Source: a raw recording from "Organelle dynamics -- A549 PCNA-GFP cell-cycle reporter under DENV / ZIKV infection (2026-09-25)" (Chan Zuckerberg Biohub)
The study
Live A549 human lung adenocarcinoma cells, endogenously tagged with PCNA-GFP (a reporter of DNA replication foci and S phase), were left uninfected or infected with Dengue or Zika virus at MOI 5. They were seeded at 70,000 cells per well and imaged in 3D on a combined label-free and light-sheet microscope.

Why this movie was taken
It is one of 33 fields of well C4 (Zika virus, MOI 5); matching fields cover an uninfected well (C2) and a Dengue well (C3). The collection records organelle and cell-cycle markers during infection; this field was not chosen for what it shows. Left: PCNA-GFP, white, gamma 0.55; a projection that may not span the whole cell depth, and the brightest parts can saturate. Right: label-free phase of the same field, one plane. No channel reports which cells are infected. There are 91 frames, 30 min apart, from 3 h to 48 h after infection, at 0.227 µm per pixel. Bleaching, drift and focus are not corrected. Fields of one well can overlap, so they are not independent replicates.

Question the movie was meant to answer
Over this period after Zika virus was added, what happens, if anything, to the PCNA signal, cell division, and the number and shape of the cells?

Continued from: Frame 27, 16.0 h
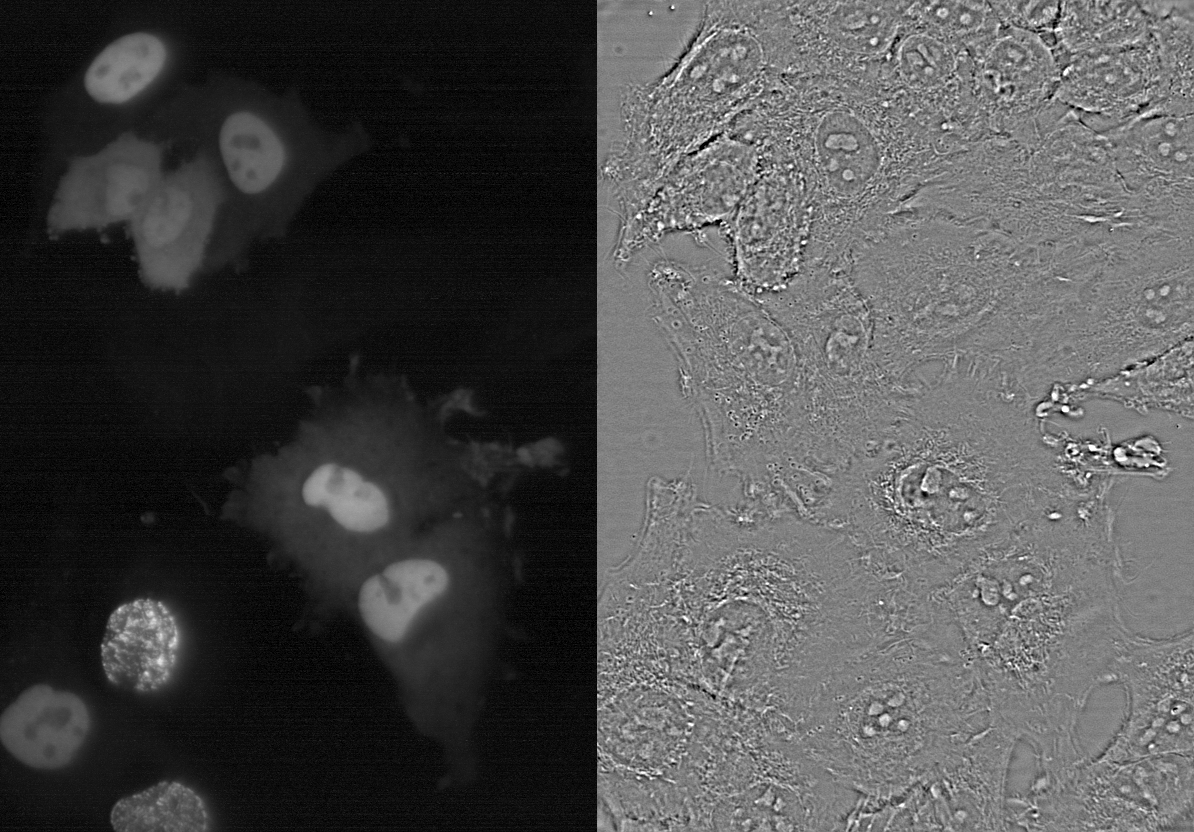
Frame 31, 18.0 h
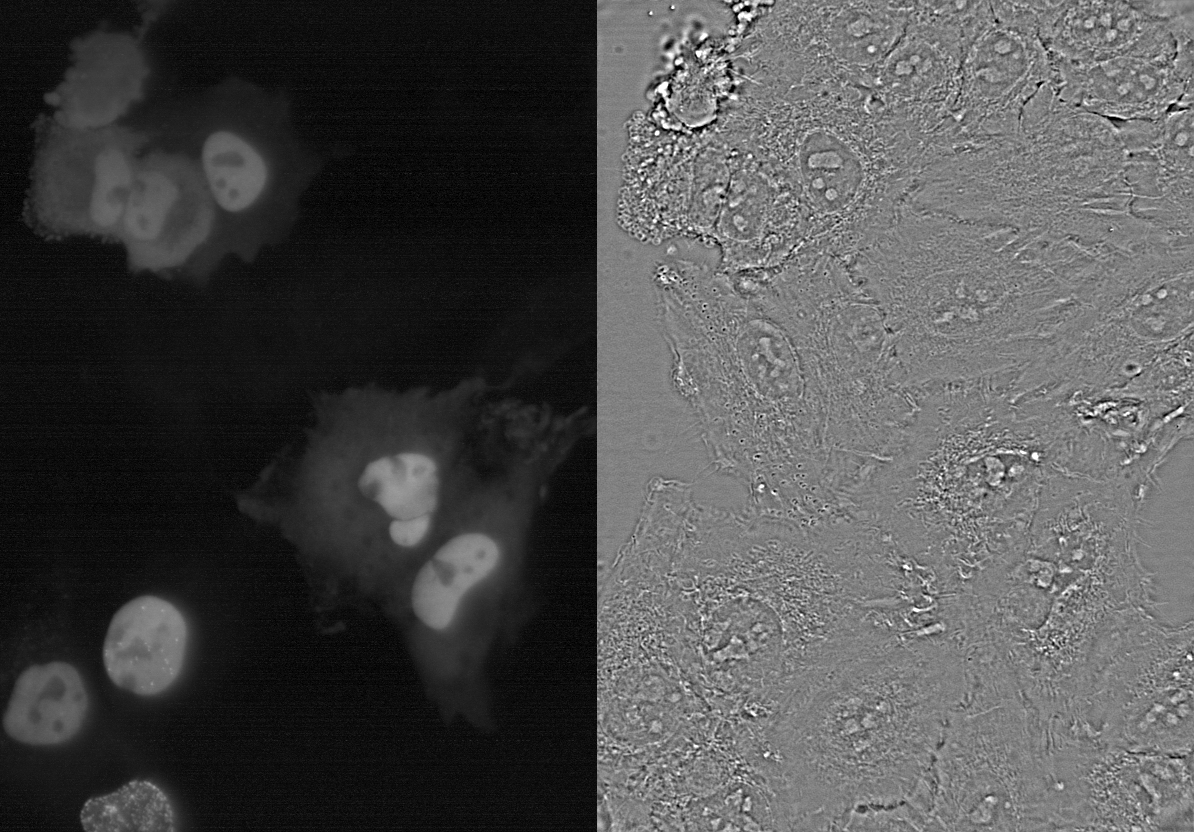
The upper neighbour leaves G2 after about 2–3 h and enters mitosis. PCNA floods its elongated body at 16.5 h, marking envelope breakdown, and the cell is round on retraction fibres by 17.0 h. At 17.5 h a dark bar, probably the metaphase plate, excludes PCNA. By 18.0 h it is irregular and heavily blebbed, probably exiting mitosis, but two daughters cannot yet be resolved, so a failed division or death is not excluded.

The longest-followed S-phase cell finishes replicating abruptly: coarse foci persist at 17.0 h, then an even signal with few spots appears by 17.5 h, giving an S phase of about 13 h.

The upper of the older daughters extrudes a nuclear lobe, from a nub at 16.5 h to a nearly pinched-off bulge by 18.0 h. The lobe retains PCNA, arguing against gross rupture. Cytoskeletal squeezing or weak lamina could cause this; uninfected A549 nuclei in this experiment can also be lobed, so a viral cause is not needed. The younger daughters' nuclei sharpen, yet much PCNA remains cytoplasmic about 3 h after division. By 17–18 h a shallow, rounded PCNA-poor area lies beside each of their nuclei, probably where packed organelles or a vacuole displace soluble protein.

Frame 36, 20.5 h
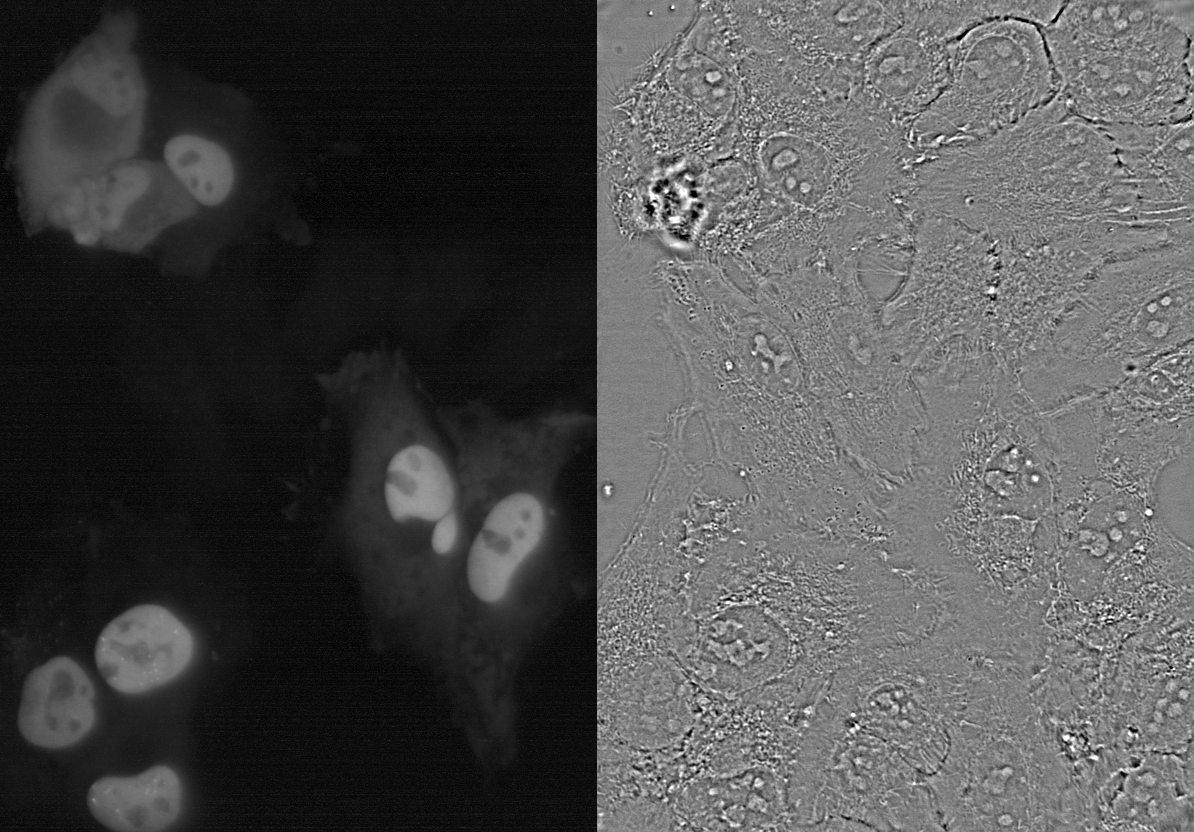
One of the two younger daughters begins to collapse, probably by apoptosis. Its nucleus is intact at 19.0 h, but by 19.5 h its body is blebbed and its PCNA irregular, and at 20.5 h it is a compact, vesiculated clump, about 5 h after division. It had carried a shallow PCNA-poor area beside its nucleus, and its sister still does. Zika cytotoxicity, division damage or other stress could explain the collapse.

The blebbed mitotic cell re-spreads by 19.0 h, arguing against death. By 20.5 h one weakly enriched nucleus lies beside a deeper, rounded PCNA-poor zone roughly 10 µm across. This may be packed ER or a viral factory, as flaviviruses gather ER into compartments of about this size (PMC10754076), but a vacuole is possible. A second daughter may lie outside the field, so failed division remains open.

The bottom replicating nucleus loses its coarse foci between 20.0 and 20.5 h, probably completing S phase. The older daughter's extruded lobe narrows but retains PCNA. In the GFP-poor sheet, one cell is in cytokinesis at 19.5 h; another, round with a chromosome plate at 20.0 h, has become two flat halves with a new border by 20.5 h, so division continues.

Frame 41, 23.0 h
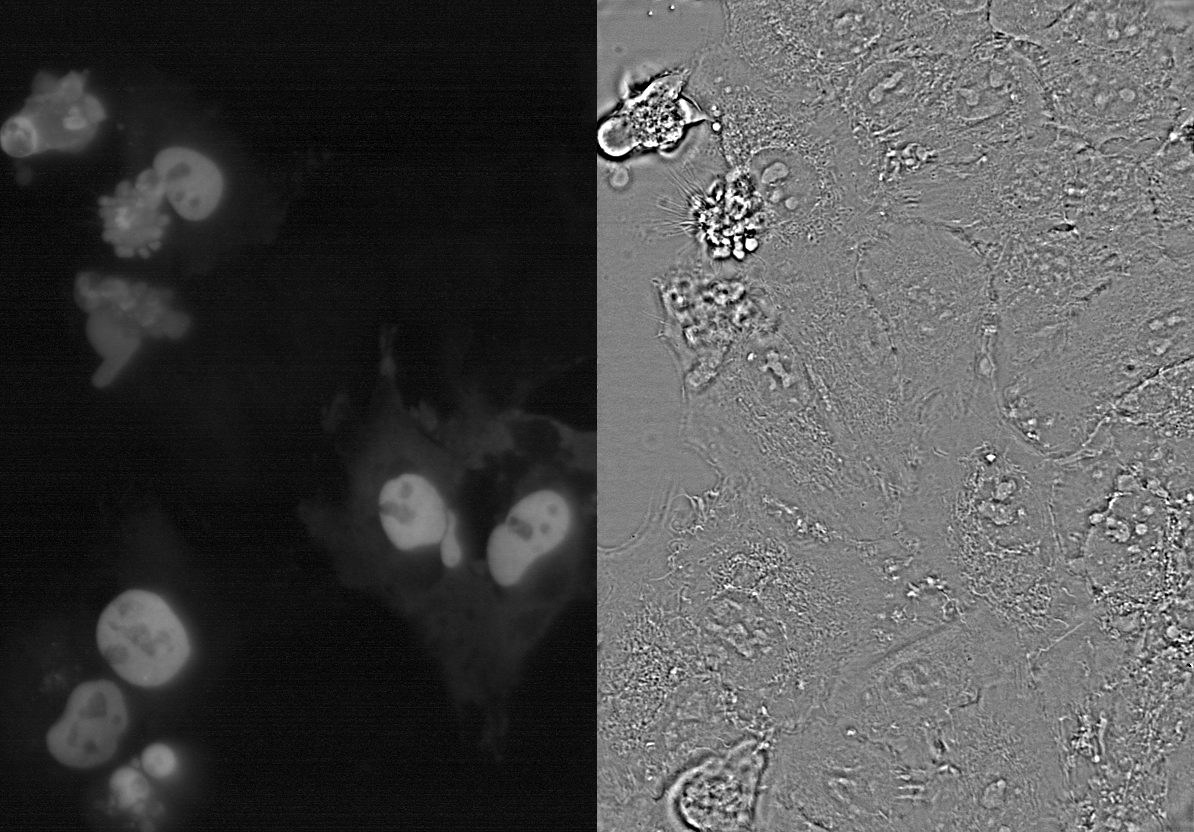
Cell death spreads to three more PCNA-bright cells, probably by apoptosis, in which caspase-driven actomyosin contraction blebs and shrinks the cell. The bottom cell goes first: its nucleus is intact at 20.5 h, its body blebbed at 21.0 h, and its PCNA gathered into compact globules by 21.5 h. It had probably just finished S phase and had not been seen to divide, so division damage cannot explain every death. The re-spread mitotic cell contracts and blebs at 22.0 h, so its recovery was temporary. The surviving younger daughter retracts at 22.5 h and blebs heavily by 23.0 h.

These last two cells, like the daughter that died first, carried a PCNA-poor zone, which hints at a link with toxicity, possibly Zika factories or vacuolation. The link is weak, because new daughters in an uninfected field can show shallower PCNA-poor areas and survive. Light damage remains possible, as the GFP-poor sheet stays largely intact; one of its cells is in metaphase at 22.0 h and flat by 22.5 h.

The older daughters remain foci-free 14.5 h after division, in a long G1 or arrest; the extruded lobe thins but keeps PCNA. The large lower nucleus, probably in G2 since 17.5 h, has not entered mitosis.

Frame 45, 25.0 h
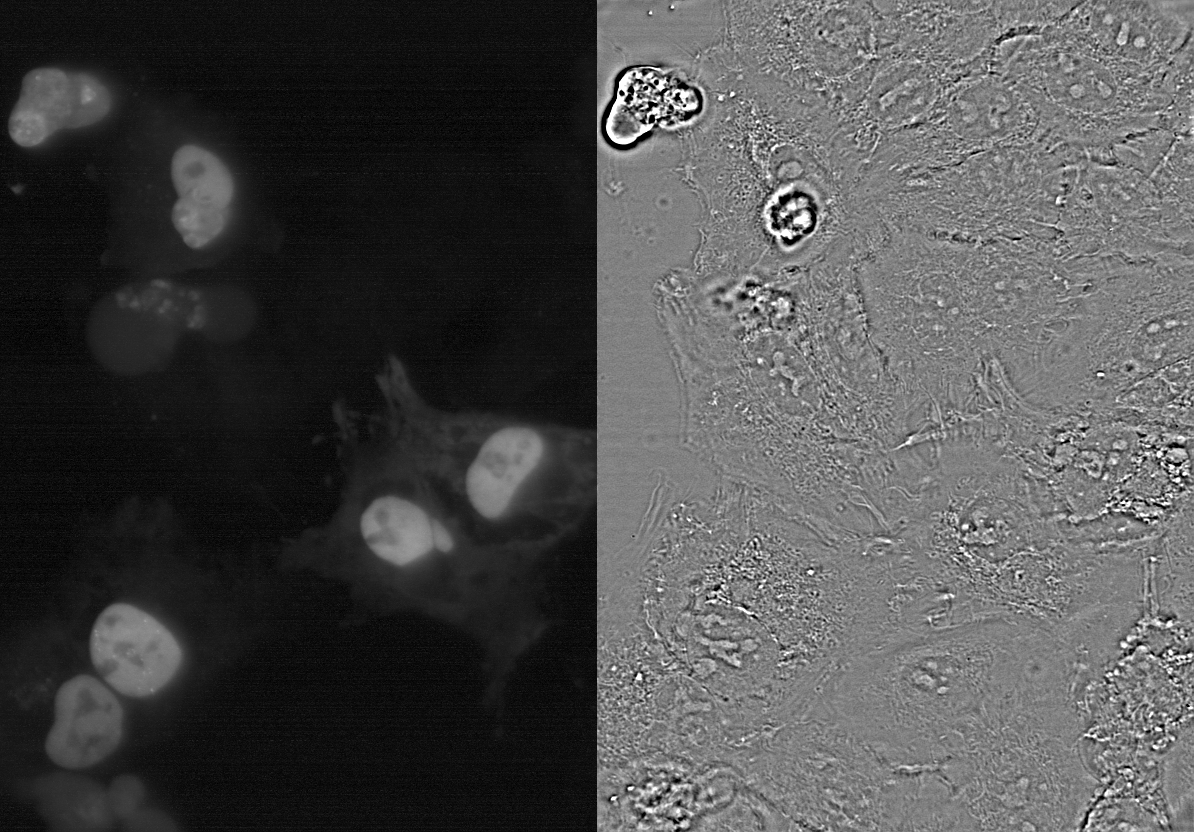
The dying cells lose their integrity, and they do so in two ways. The lowest of the upper dying cells swells into smooth, dim PCNA-filled balloons around a speckled remnant by 23.5 h. The bottom cell also balloons by 24.0 h, and its PCNA fades by 25.0 h. Swelling with such faint phase contrast suggests that water enters as the membrane fails, diluting and probably leaking PCNA. This fits secondary necrosis after apoptosis, although gasdermin-mediated lysis could look alike. The blebbed cell above instead condenses into a compact sphere, loses its retraction fibres and ends up over the living neighbour's nucleus; engulfment is possible but not shown.

The older daughters survive and keep remodelling their protrusions. Their nuclei remain foci-free 16.5 h after division, and the extruded lobe shortens back toward its nucleus with PCNA retained, further arguing against rupture. In the large lower nucleus a few small PCNA puncta, present since S phase ended and faint at 23.5–24.0 h, brighten slightly by 25.0 h; lingering clamps or repair fit better than a new S phase.

No new mitosis appears in the GFP-poor sheet. The two daughters born there at 20.5 h lose the border between them by about 24.5 h, with their nuclei drawing together, so cytokinesis may have failed late; overlap could look alike. Zika remains a plausible but unproven cause of the deaths.

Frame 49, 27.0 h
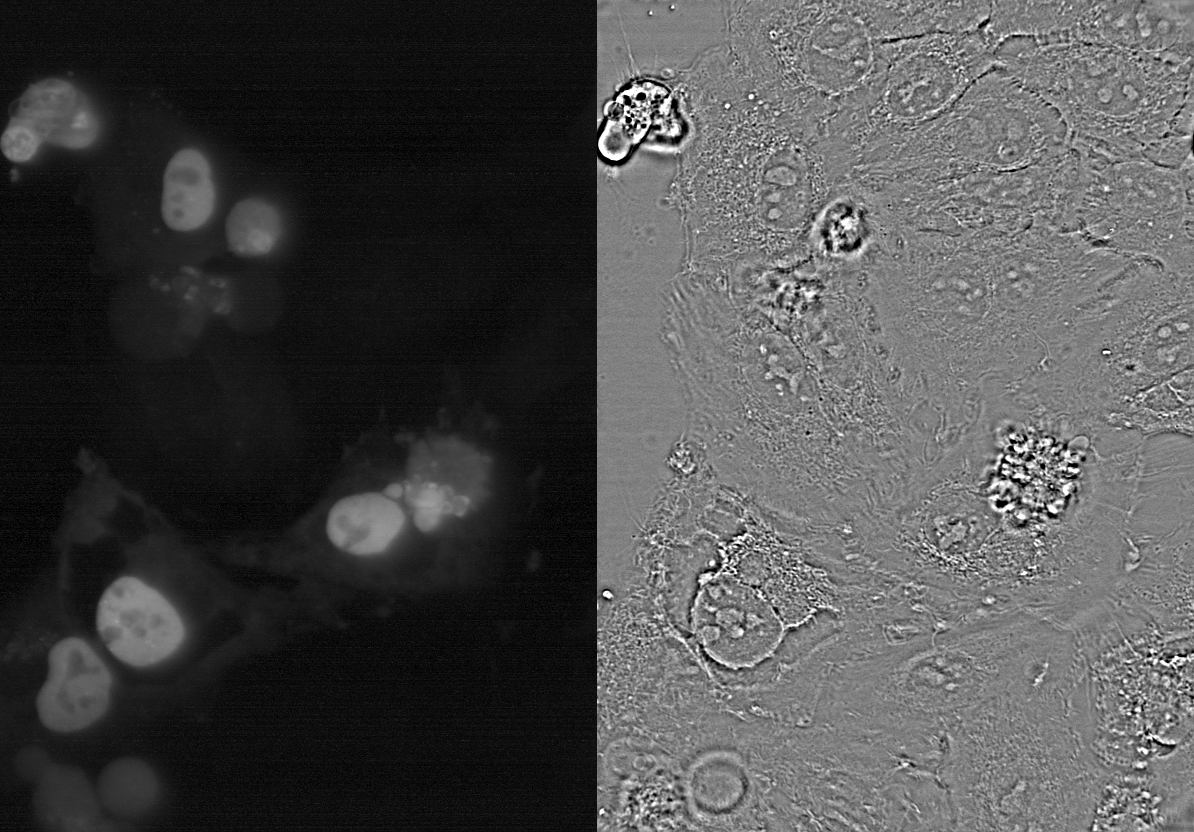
Another PCNA-bright cell dies, probably by apoptosis: the lobe-free older daughter, about 18 h after its division. It is spread with a smooth nucleus at 26.0 h; by 26.5 h its margin blebs, its nucleus is shrunken and angular, and a rounded PCNA-poor zone stands out beside it. By 27.0 h it is a granular clump with PCNA in globules beside a diffuse, rounded body. Its PCNA was nuclear and foci-free beforehand, so it probably died from G1 or arrest rather than during replication or mitosis.

Its sister survives, but the extruded lobe separates from the nucleus by 26.5 h as a PCNA-retaining, micronucleus-like body; a thin connection may remain. This reverses the lobe's apparent retraction.

The large lower nucleus keeps its few small puncta through 27.0 h without the dense foci of S phase, favouring limited repair or lingering clamps. Its cytoplasm retracts into strands, leaving irregular PCNA-poor gaps on both sides of the nucleus, so it may be failing too, although these gaps look less like the rounded zones of the cells that died.

The condensed corpse moves off its neighbour's intact nucleus, making engulfment less likely. Zika's role remains unproven.

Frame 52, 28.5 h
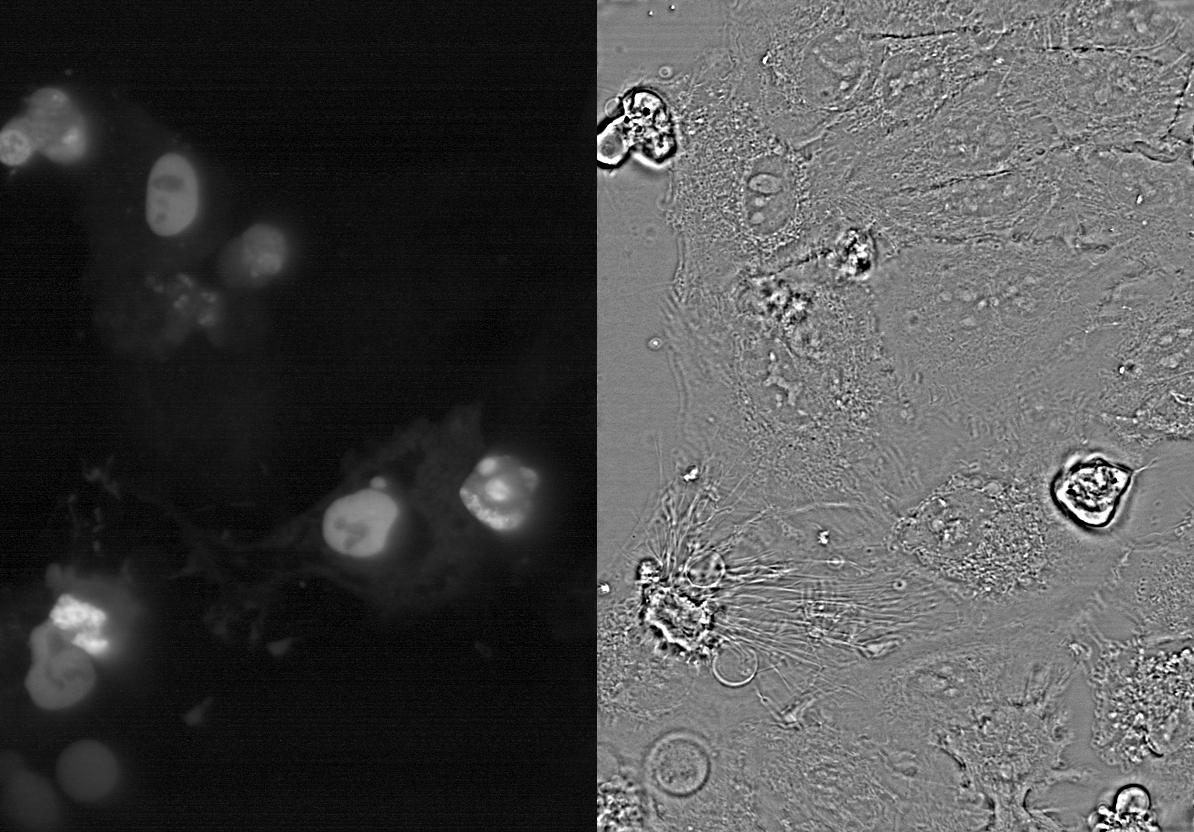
The large lower cell dies without dividing, about 11 h after its S phase ended, in a prolonged G2 or arrest. Its nucleus is intact and smooth at 28.0 h, but by 28.5 h the body has collapsed onto long retraction fibres, leaving PCNA-bearing scraps along its old footprint. PCNA sits in dense, bright clumps rather than spreading as it does at mitotic entry, so this is probably apoptotic contraction and nuclear condensation. Its cytoplasm had thinned into strands around PCNA-poor gaps for about 2 h beforehand, so retraction preceded collapse; several earlier victims carried PCNA-poor areas too, but that does not identify a viral cause.

The dying older daughter goes from a loose, lobulated mass at 27.5 h to a compact sphere by 28.0 h. Its sister still holds the micronucleus-like body, but its nucleus now indents beside a PCNA-poor zone, possibly the same early toxicity.

In the GFP-poor sheet, one cell retracts its margins by 28.5 h and another, at the lower edge, becomes round and blebbed, either dying or in mitosis. If these are dying, injury is not limited to PCNA-bright cells, weakening the case for GFP-dependent light damage.

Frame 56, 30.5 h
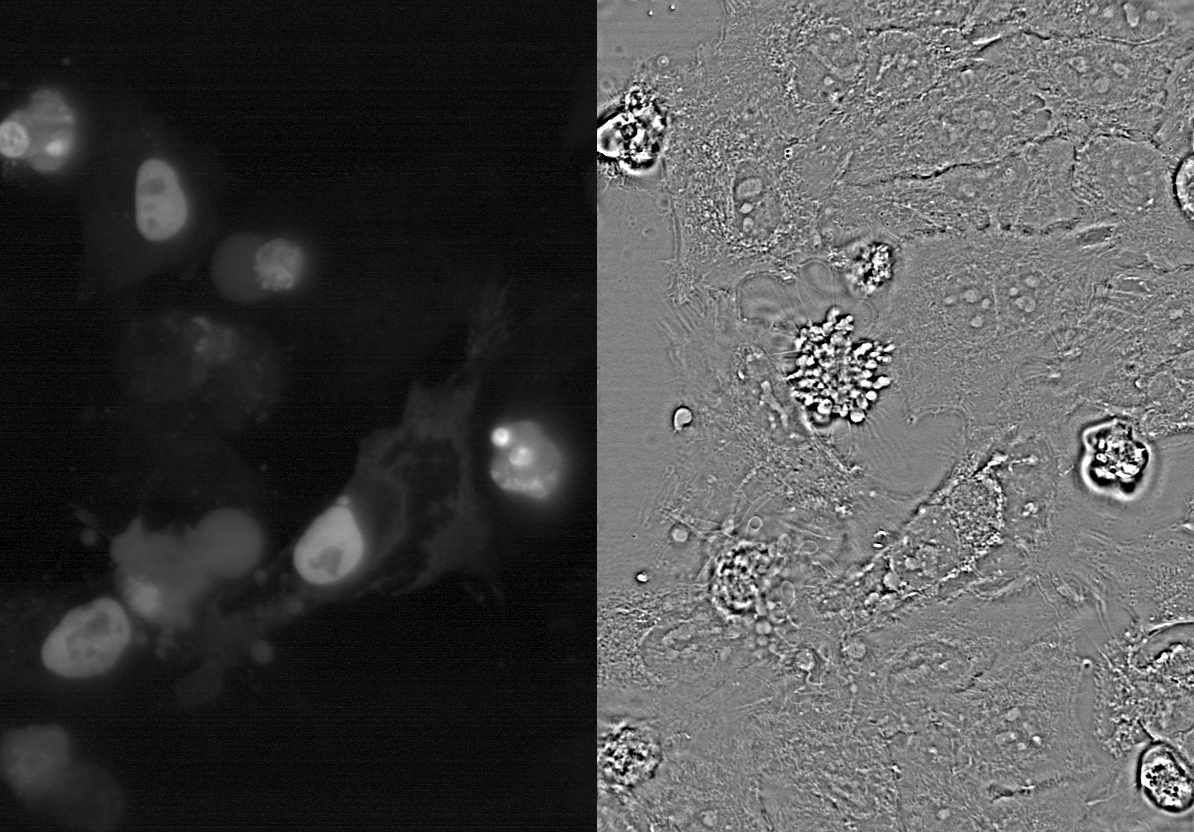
Death now clearly reaches the GFP-poor population. A cell below the upper corpses is flat until 29.5 h, carries vesicles at 30.0 h and by 30.5 h is a ball of dense blebs, probably apoptotic because mitotic rounding rarely blebs this heavily. GFP-dependent light damage therefore cannot easily explain every death, though Zika's role remains unproven. The rounded cell at the sheet's lower edge condenses instead of leaving flat daughters, also favouring death; another at the far margin rounds, possibly in mitosis. Much of the sheet stays flat.

The collapsed G2-like cell retains PCNA in a compact, smooth nucleus from 29.0 to 30.0 h, so its earlier bright clumps were more likely a crumpled nucleus than fragmentation. By 30.5 h that nuclear signal drops while the cytoplasm and its swelling balloon brighten, suggesting nuclear barrier failure before complete plasma-membrane leakage.

The surviving older daughter is still foci-free 22 h after division. Its PCNA-poor zone persists, its nucleus flattens against it, and it still extends protrusions.

